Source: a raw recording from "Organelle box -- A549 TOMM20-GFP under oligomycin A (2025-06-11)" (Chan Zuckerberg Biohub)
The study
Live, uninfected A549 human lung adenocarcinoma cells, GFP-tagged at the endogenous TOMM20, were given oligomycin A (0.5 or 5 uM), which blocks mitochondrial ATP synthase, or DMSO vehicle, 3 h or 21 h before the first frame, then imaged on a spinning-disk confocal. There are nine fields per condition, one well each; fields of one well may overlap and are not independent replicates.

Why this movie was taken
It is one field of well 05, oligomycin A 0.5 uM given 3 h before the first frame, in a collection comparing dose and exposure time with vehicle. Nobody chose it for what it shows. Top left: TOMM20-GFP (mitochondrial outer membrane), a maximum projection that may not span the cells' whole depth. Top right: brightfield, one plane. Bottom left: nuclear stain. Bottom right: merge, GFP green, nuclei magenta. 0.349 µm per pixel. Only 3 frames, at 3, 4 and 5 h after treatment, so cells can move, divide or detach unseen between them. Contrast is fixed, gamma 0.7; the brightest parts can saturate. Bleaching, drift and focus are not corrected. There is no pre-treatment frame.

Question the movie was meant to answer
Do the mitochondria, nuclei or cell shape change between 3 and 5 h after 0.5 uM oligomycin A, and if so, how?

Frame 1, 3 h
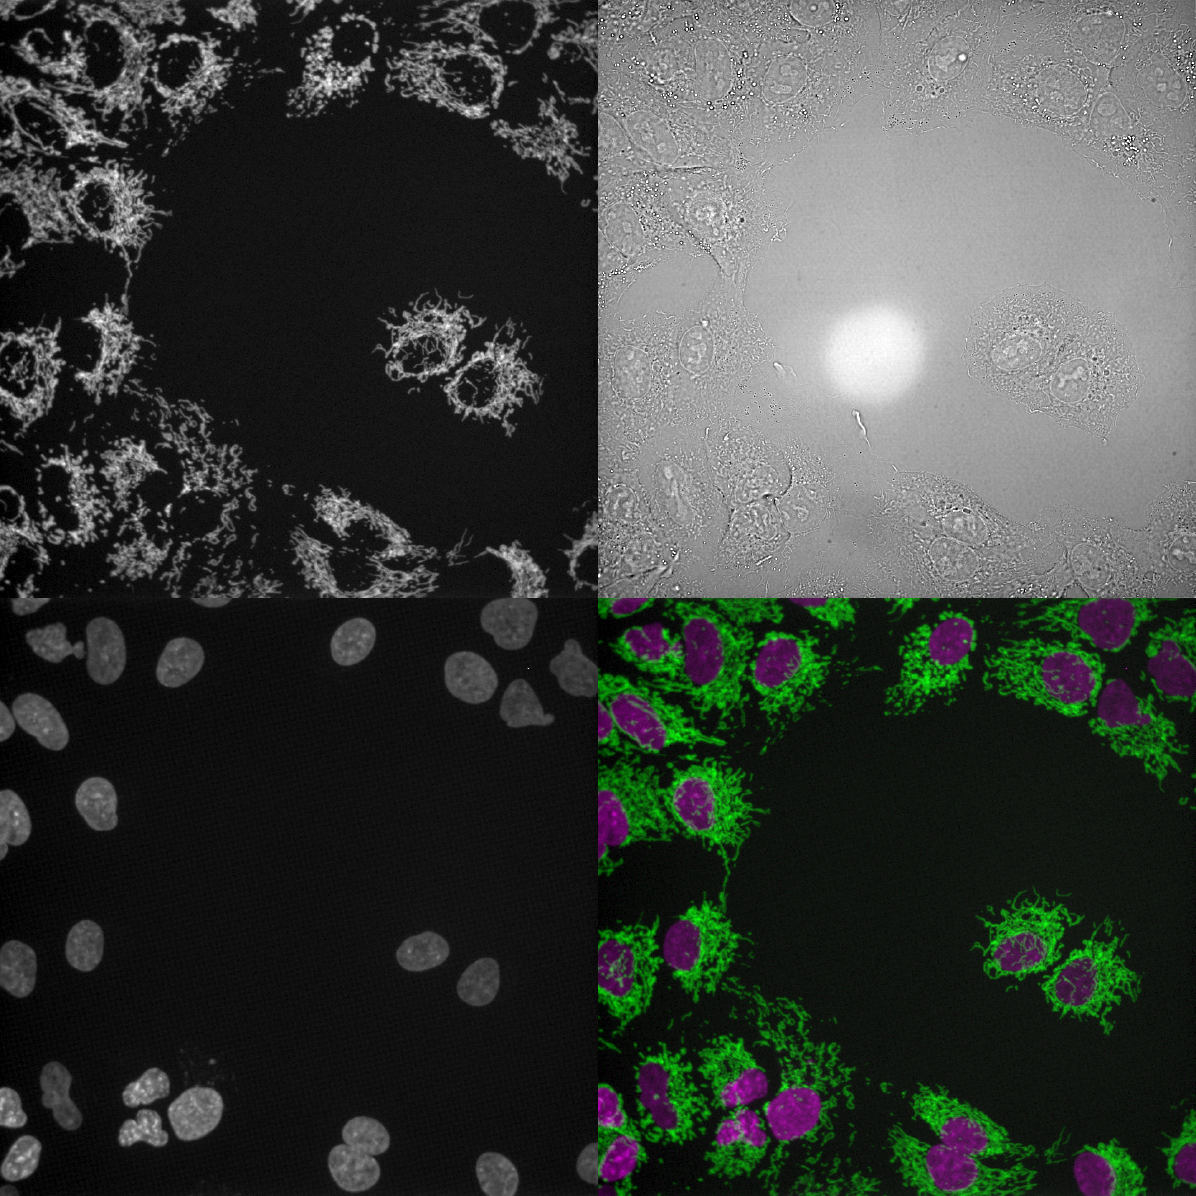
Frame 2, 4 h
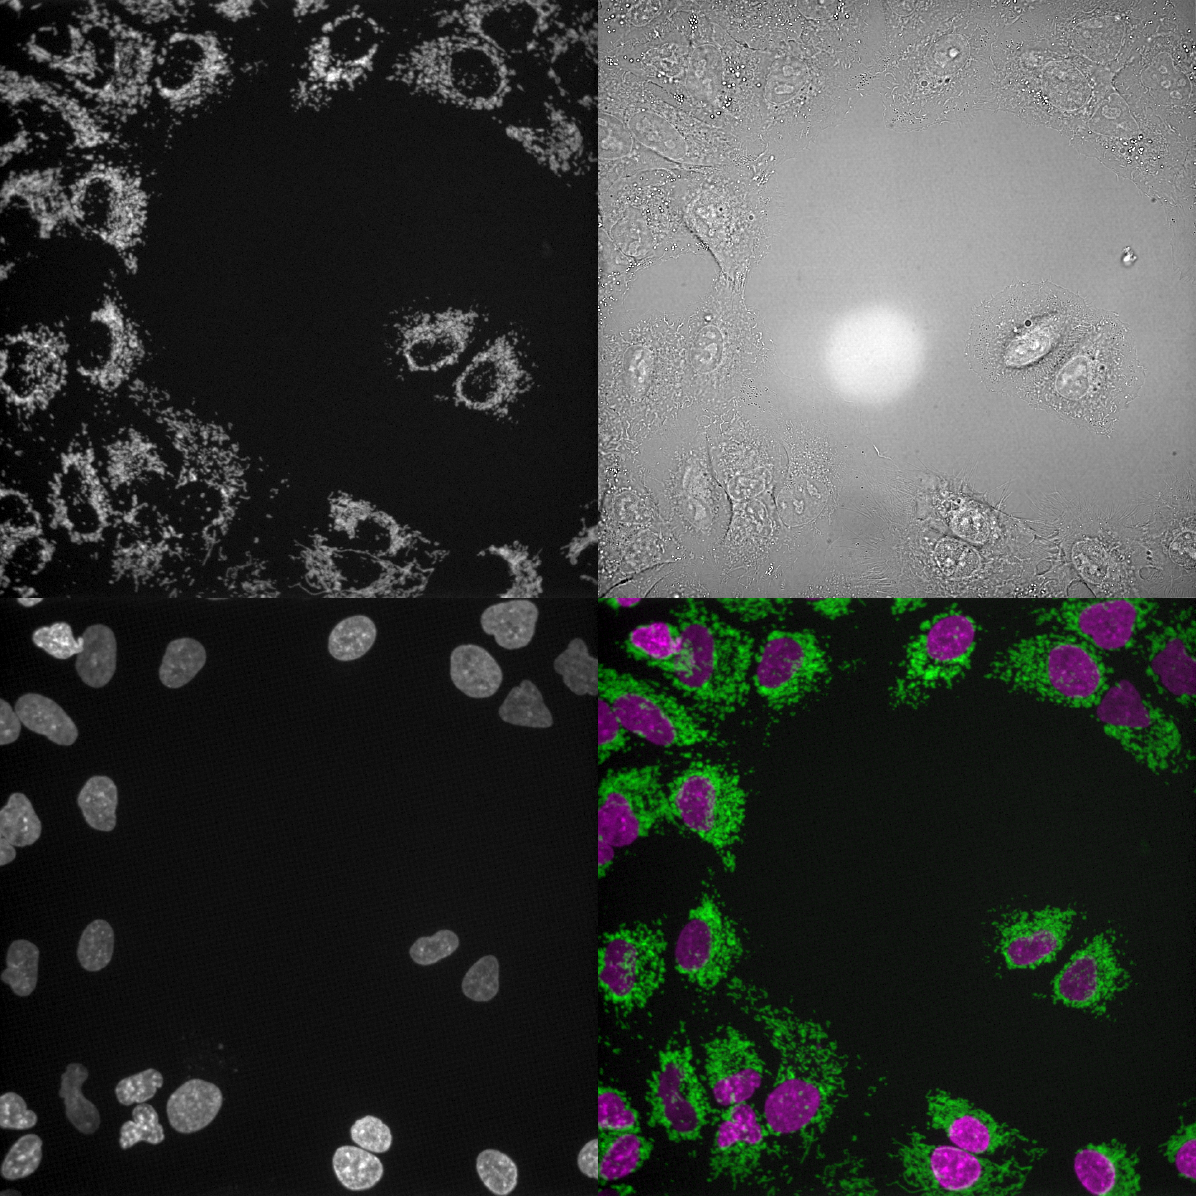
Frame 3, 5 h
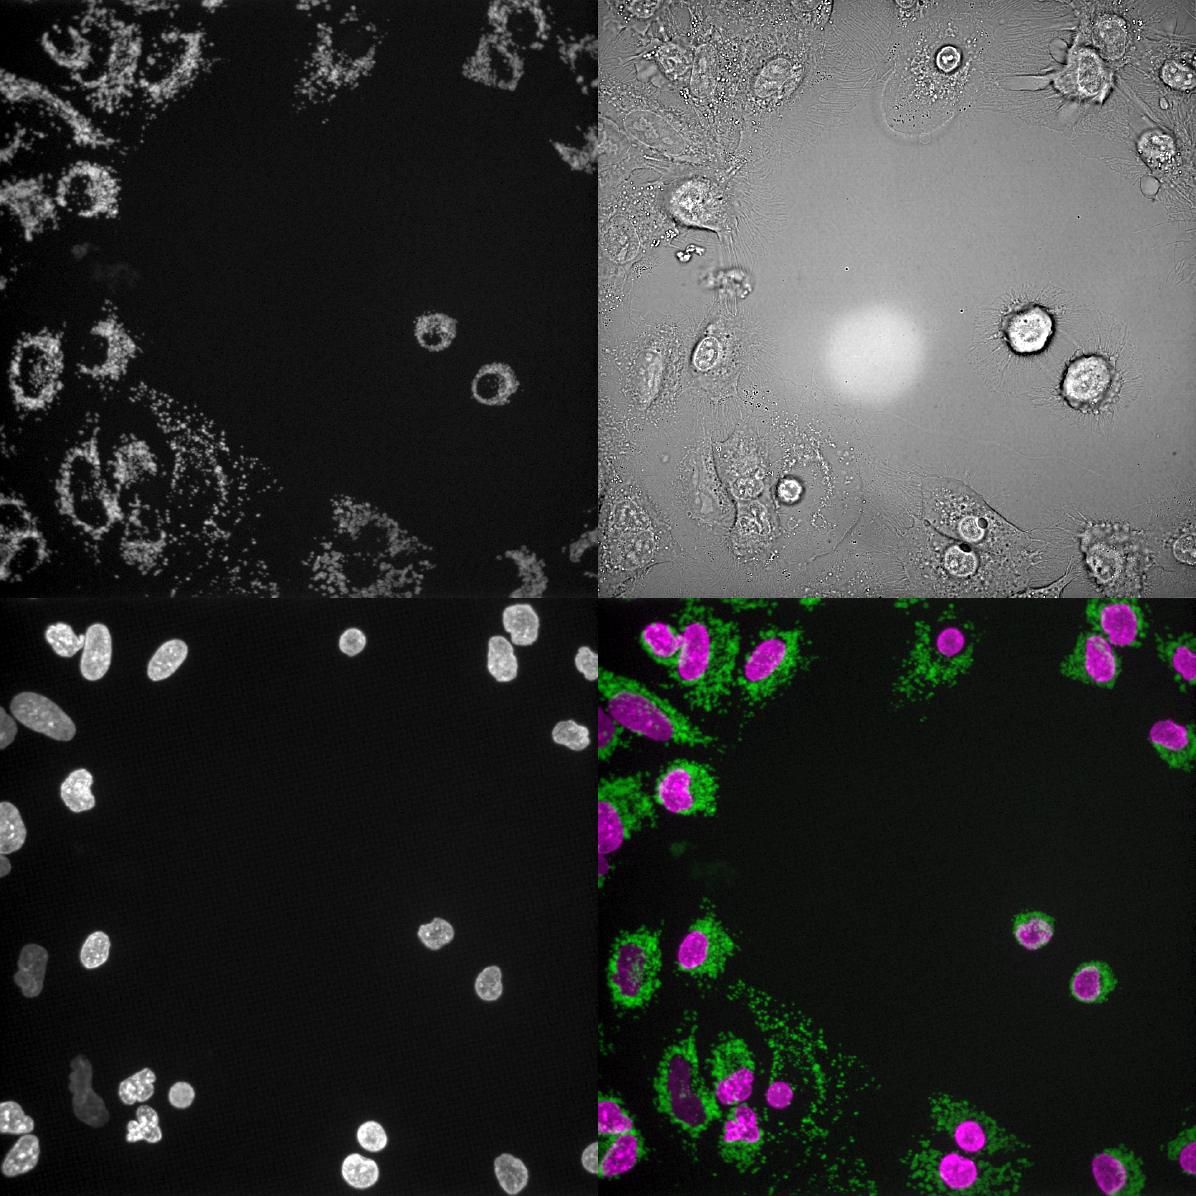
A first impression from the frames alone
Mitochondria fragment field-wide in the first imaged hour, after three hours of drug had left tubules intact. At 3 h most cells keep long branched tubules; by 4 h almost all hold short rods and dots (earlier notes: typical piece about 2.8 to 2.1 µm). Cells that differ in shape, contact and nuclear staining change together, so a shared trigger is likelier than independent ATP failure. The notes report that cells given this dose 21 h before imaging also fragment in their first imaged hour, while vehicle cells shorten less. Inference: blocked ATP synthase may prime mitochondria (higher membrane potential, more oxidant production), and the imaging light then tips them into fission.

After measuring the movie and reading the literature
Drugged mitochondria break up once imaging starts
In lung cancer cells given a low dose of an ATP-synthase blocker, mitochondria were still mostly long threads at the first picture, whether the drug had been present for 3 or 21 hours, and within the next hour they shortened in 66 of 76 tracked cells; untreated cells did so too but less (35 of 52), so the imaging session probably contributes, while light as the cause was not tested.

What the claim most needs, unimaged wells and varied light, does not exist in this dataset, so the trigger and mechanism remain untested.

Oligomycin blocks the enzyme that makes mitochondrial ATP. In this field mitochondria are mostly long threads three hours after 0.5 µM drug and mostly short rods and dots an hour later. The change is real: mean connected length falls from 6.1 to 4.4 µm, free ends per length rise 24%, and 21 of 24 tracked cells shorten. Dimming or blurring frame 1 does not reproduce it. True defocus, or tubules leaving the projected depth, cannot be simulated from a projection; that short pieces appear in cells that stay spread argues against it.

The informative part is the comparison. One field given the same dose 21 h before imaging also starts as threads and also shortens in the next hour (30 of 36 cells), as does a second 3 h field (15 of 16). Had the drug alone set the time, the 21 h cells should already have been fragmented unless they had recovered. Across the three 0.5 µM fields 66 of 76 cells shorten; in two vehicle fields 35 of 52 do. Field mean length falls 26-30% against 11-13%, and the ordering holds at four thresholds.

Several measurements cut the other way. Median piece length falls equally in matched drug and vehicle fields. Falls above 20% are about as frequent in the 21 h drug field (19 of 36) as in the 3 h vehicle field (18 of 36). This movie against its own vehicle gives p=0.12; only pooling cells gives 0.018. The second drug field's cells no longer differ from frame 1 by frame 3. Each condition has one well.

So shortening appears linked to the session rather than to time since drug, and 0.5 µM may deepen it. Light is one candidate; staining, medium change, temperature and CO2 are others. Brighter nuclear stain did not predict shortening by frame 2. In the 3 h vehicle field cells round up by the last frame, so that session was stressful without drug. At 5 µM mitochondria are already short at first frame, so the drug may act alone at higher dose. The record mentions four acquisitions, the movies show three.

Both ingredients are known: oligomycin alone fragments fibroblast mitochondria at 6 h (PMC11089353), and imaging light reshapes mitochondria (PMC11853634). I found no test of their combination. Fixed unimaged wells crossed with light dose and nuclear stain, in replicate wells, would decide. Until then this is a caution that imaging may contribute to the apparent drug effect.

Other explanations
1. Imaging or handling stress with no drug interaction, about 0.28. For: 35 of 52 vehicle cells shorten; median length falls equally in matched pairs; one well each. Against: all three 0.5 µM fields exceed both vehicle fields in mean length and free ends at four thresholds.
2. Ordinary delayed oligomycin fragmentation on the drug's own clock, about 0.2. For: oligomycin alone fragments fibroblast networks at 6 h (PMC11089353); 5 µM is short-pieced at first frame. Against: the one 21 h 0.5 µM field starts tubular, which would need recovery, adaptation or drug loss, then a second event coinciding with imaging.
3. Session stress other than light (dye addition, temperature, CO2, medium change) plus drug: inseparable here, roughly a third of the 0.42 above. Rounding in the 3 h but not the 21 h vehicle field suggests wells were not handled or did not fare alike.
4. Projection, focus, bleaching or thresholding, about 0.05. Dimming and in-plane blur do not reproduce it. Real defocus, or tubules leaving the projected depth and appearing cut, cannot be simulated from a projection and was not tested. Against: pieces are short even in spread cells of the 21 h field.
5. Retraction or rounding crowding the network, about 0.05. The isolated pair does retract, but overlap in a projection would merge pieces and lengthen them.

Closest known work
Nearest: PMC11089353 (opened): oligomycin alone fragments mitochondria in human fibroblasts at 6 h, later and less than combined with respiratory-chain inhibitors, and hyperpolarises them. Same: drug and direction. Differs: time since drug decides; no 21 h tubular state and no imaging trigger in the passages read. Left as possibly new: threads persisting at 21 h of low dose and shortening after imaging begins, seen in one field.
PMC7568535 (opened): 1 µM oligomycin A for 30 min fragments neuronal mitochondria, with brief hyperpolarisation, then depolarisation and oxidants. Differs: neurons, minutes, no light test.
PMC11853634 (opened): excitation light with red mitochondrial dyes reshapes fibroblast mitochondria, more with more exposure. Differs: dye, pearl-necklace form; no oligomycin in the passages found.
PMC8870661 (opened): near-infrared laser on the nucleus of A549 cells triggers mitochondrial fission within 10 min. Same cell line; no oligomycin in the passages found.
PMC6277708 (not opened; abstract): blue light for up to 12 h alters mitochondrial dynamics in retinal cells.
PMC11468280 (opened): Hoechst time-lapse needs very low dye and light. PMC11567556 (opened): low light already changes mitochondrial gene expression.
I found no paper testing an oligomycin-by-imaging-light interaction.

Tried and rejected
Fixed-threshold segmentation was replaced because bleaching could break objects. The ratio of fine to coarse texture barely moved in main (0.577 to 0.573) and fell in vehicle 3 h (0.601 to 0.577), so it neither shows the change nor excludes slight softening of focus there.
Frame 3 length is unreliable where cells have rounded, so conclusions use frames 1-2; I still report that the second 0.5 µM field rises from 4.48 to 5.10 µm by frame 3, against a lasting change.
Stain brightness did not predict length change between frames 1 and 2 in any field. Between frames 1 and 3, two fields reached p<0.05 in opposite directions: 21 h drug rho 0.37 (brighter cells shorten less), 21 h vehicle rho -0.56 (brighter cells shorten more, as dye photosensitisation would predict); uncorrected for many tests.
Connected-object length in a projection is not true mitochondrial length. No overlapping fields were identified for a double-light-dose test.

